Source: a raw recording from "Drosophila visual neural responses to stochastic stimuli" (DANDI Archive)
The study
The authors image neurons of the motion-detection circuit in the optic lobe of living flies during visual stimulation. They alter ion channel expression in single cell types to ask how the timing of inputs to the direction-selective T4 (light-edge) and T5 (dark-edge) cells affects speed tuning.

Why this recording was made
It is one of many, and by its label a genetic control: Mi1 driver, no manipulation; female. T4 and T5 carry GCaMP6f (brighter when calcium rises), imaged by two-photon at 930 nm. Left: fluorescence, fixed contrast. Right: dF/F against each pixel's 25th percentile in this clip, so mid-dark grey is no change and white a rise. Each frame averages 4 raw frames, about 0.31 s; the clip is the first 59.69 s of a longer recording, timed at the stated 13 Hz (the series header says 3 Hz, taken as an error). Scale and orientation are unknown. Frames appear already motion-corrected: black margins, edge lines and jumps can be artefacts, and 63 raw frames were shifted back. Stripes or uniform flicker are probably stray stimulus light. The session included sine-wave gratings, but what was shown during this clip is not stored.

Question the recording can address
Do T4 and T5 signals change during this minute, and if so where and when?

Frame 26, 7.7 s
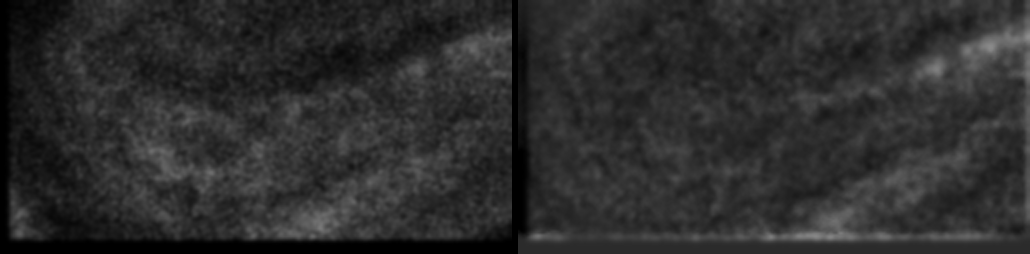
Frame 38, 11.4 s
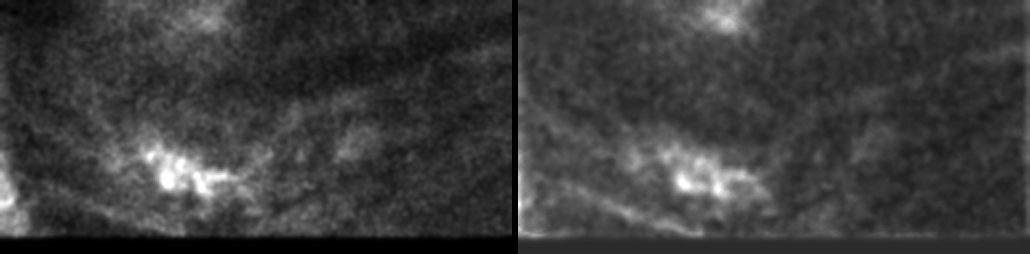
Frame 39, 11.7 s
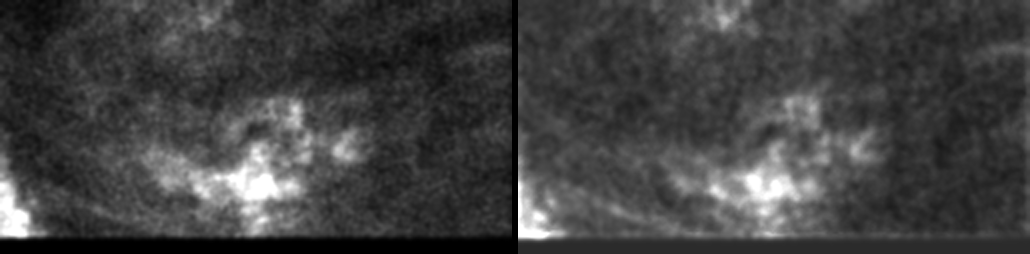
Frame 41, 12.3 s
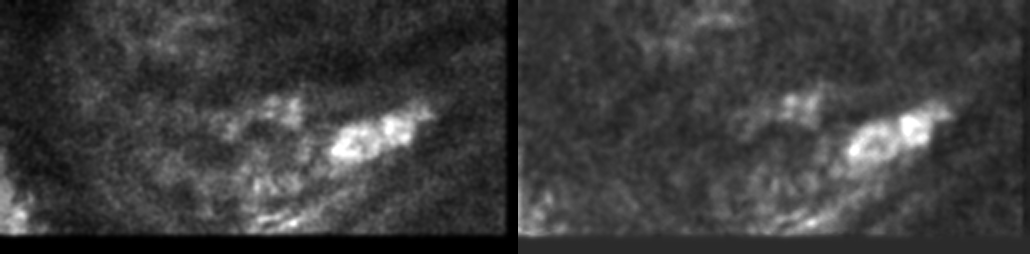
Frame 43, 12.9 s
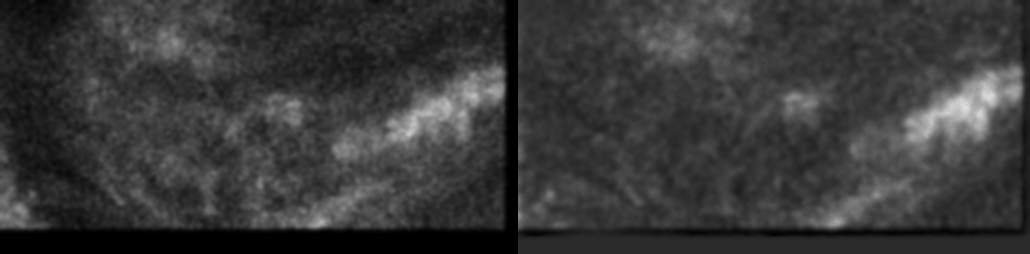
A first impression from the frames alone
Stationary groups recur every ~24 s, half the ~48.6 s cycle of the directional sweeps. Seen in frames: the outer hollow group is raised weakly at 1.5 s, then at about 25.5 and 49.2 s. The outer corner is raised at 5.8-8.6, 30.8-32.0 and 54.5-57.8 s. The inner broken ring or clumps appear at 10.2, 33.5 and 57.8 s, the upper border at about 10, 34 and 59 s and again at about 27 and 51 s, and the mid-band row at 16-19 and 40 s. Each interval is close to 24 s, while a sweep of the same direction and shape returns only after about 48.6 s. Inference: these T4/T5 groups may not distinguish the two halves of the cycle. They could follow brightness or edge polarity, or an orthogonal motion repeated in each half. The notes treat them mostly as separate local events and do not join them into one ordered chain. Against it: the upper border is not clearly strong at 2-4 s, and its 51 s response is only about a third of the 27 s one.

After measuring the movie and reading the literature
Fixed spots repeat at half the stimulus cycle
In one fly's motion-detecting cells, some fixed spots brighten about every 24 seconds while waves of activity cross twice one way and then twice the other, which would fit light and dark moving edges taking turns, although the stimulus record needed to prove it is missing.

What would settle this, the stimulus log and many cycles, was unavailable, and none of the six movies shows both the sweep order and the light cycle clearly.

T4 cells report brightening edges and T5 darkening edges, each in one of four directions (established; PMC5582866 abstract). The first reader saw fixed neurite groups recur every ~24 s, half a ~48.6-s cycle, and suspected that they ignore the difference between the halves.

In the main movie the recurrence is real but uneven. Pattern similarity has local peaks near 24 and 48.6 s, also after smooth light is filtered out. The upper border (10.8, 34.8, 59.1 s) and the patch below it (27.7, 52.3 s) fit best. Outer hollow, outer corner and inner ring also brighten at other sweeps, so one ordered chain is not supported. Patterns between sweeps alternate with this timing better than at any of 194 other alignments, but the windows were chosen after inspection, a whole-half-cycle test was not significant, and the first interval, 2.5-8 s, hardly matches its later counterparts (0.11, 0.07).

The comparison with sweeps is wrong. Activity crosses rightwards at 11-13 and 23-26 s, then leftwards at 33-36 and 45.5-48 s. Timing maps agree for both same-direction pairs (+0.42, +0.74) and reverse for all four opposite pairs. One of five other movies, rec_15983070, shows the same order.

In three of five other flies, background light rises near 11 s, falls near 23, rises near 34 and falls near 47 s, the sweep times. The simplest joint reading is light edge right, dark edge right, light edge left, dark edge left. Polarity would then repeat every ~24 s. This supports the reader's brightness-or-polarity idea by inference across flies: polarity itself is untested in the main fly, and rec_15983070 has sweeps without the 24-s pattern. The alternation test passed 5% in 0 of 5 other movies.

Averaging four frames cannot produce a 24-s period, and even and odd frames agree. The excerpt, about 1.2 cycles, is the main weakness; alignment jumps at 25-27 and 46 s and unmeasured depth movement may contribute.

The source paper could not be opened. The nearest opened paper begins T4/T5 recordings with ON and OFF edges in four directions to select cells (PMC13211874). What remains is a tentative decoding of an undocumented stimulus, not new biology. A sustained, direction-blind signal between sweeps is possible but rests on two plateaus in one movie.

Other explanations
(a) Orthogonal motion in each half: ~12%. Control windows between sweeps in the main movie give no consistent axis (vertical rank correlation -0.19 to 0.21, 8-19% of pixels active), and background light is flat between sweeps in three other flies. Against excluding it: no log.
(b) Smooth stray light alone: ~3%. The recurrence survives high-pass filtering; stray light does dominate the mean in rec_15982379.
(c) Brain movement, focus or alignment: ~10% as main cause. In-plane shifts of the compared segments are within 0.5 half-pixels, but black margins and jumps occur at 25.5-27 and 46 s, a margin edge shows in the 27-32 s map, and depth is unmeasured.
(d) Chance or drift: ~7%. One or two repeats per group and a non-significant whole-half-cycle test; against it, the alternation test.
(e) Groups that ignore motion altogether: untested as a cell property. The inner ring, outer hollow and outer corner also peak at sweeps, which speaks against it for these three.
Rivals overlap, so the figures do not sum to one.

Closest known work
Nearest opened: PMC13211874. T4/T5 two-photon recordings always started with ON and OFF edges moving in four directions, used to pick terminals by contrast and direction preference. Same: both polarities and several directions at the start of a recording. Differs: another laboratory, 20 deg/s, pseudorandom repeated order, four directions; no 24/48-s recurrence in the passages read. Left as new here: only the inferred order and timing of one undocumented stimulus, no new biology. PMC5047565 (opened in part): T4/T5 terminals form topographic direction maps; no polarity cycle in the passages read. PMC5582866 (abstract only): T4 responds to increments, T5 to decrements, each with four direction subtypes. PMC8371135 (abstract only): contrast opponency in T5.

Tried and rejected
Mirror-time recurrence: no consistent peak in the main movie. Whole-half-cycle circular-shift test: not significant in the main movie. 5.8-s blocks: same-polarity pairs highest in the main movie (onset 0.108, 0.189; late 0.230, 0.327), of which three of four exceed the null 95th percentile (0.159); same-direction blocks average out (0.035, -0.024). Dim-pixel light readout in the main movie gave missing values, then r 0.54; it failed in rec_15983070 and rec_15982779. Sweep direction by rank correlation is unreliable where few pixels are active: control windows reach 0.74 in rec_15983070 with 2-5% active. Slightly different segments and mask gave 0.36 and 0.22 within states, -0.18 to -0.36 across. 

PROJECTION, AVERAGING, EXCERPT: one plane, no projection. 4-frame averaging cannot create 24 s; even and odd frames agree, though the raw 13-Hz frames were not available. A two-frame flicker seen in the matrices was smoothed over. Excerpting matters most: about 1.2 cycles of a recording some 16 times longer. Times assume 13 Hz; the absolute periods depend on it, their 1:2:4 ratio does not.

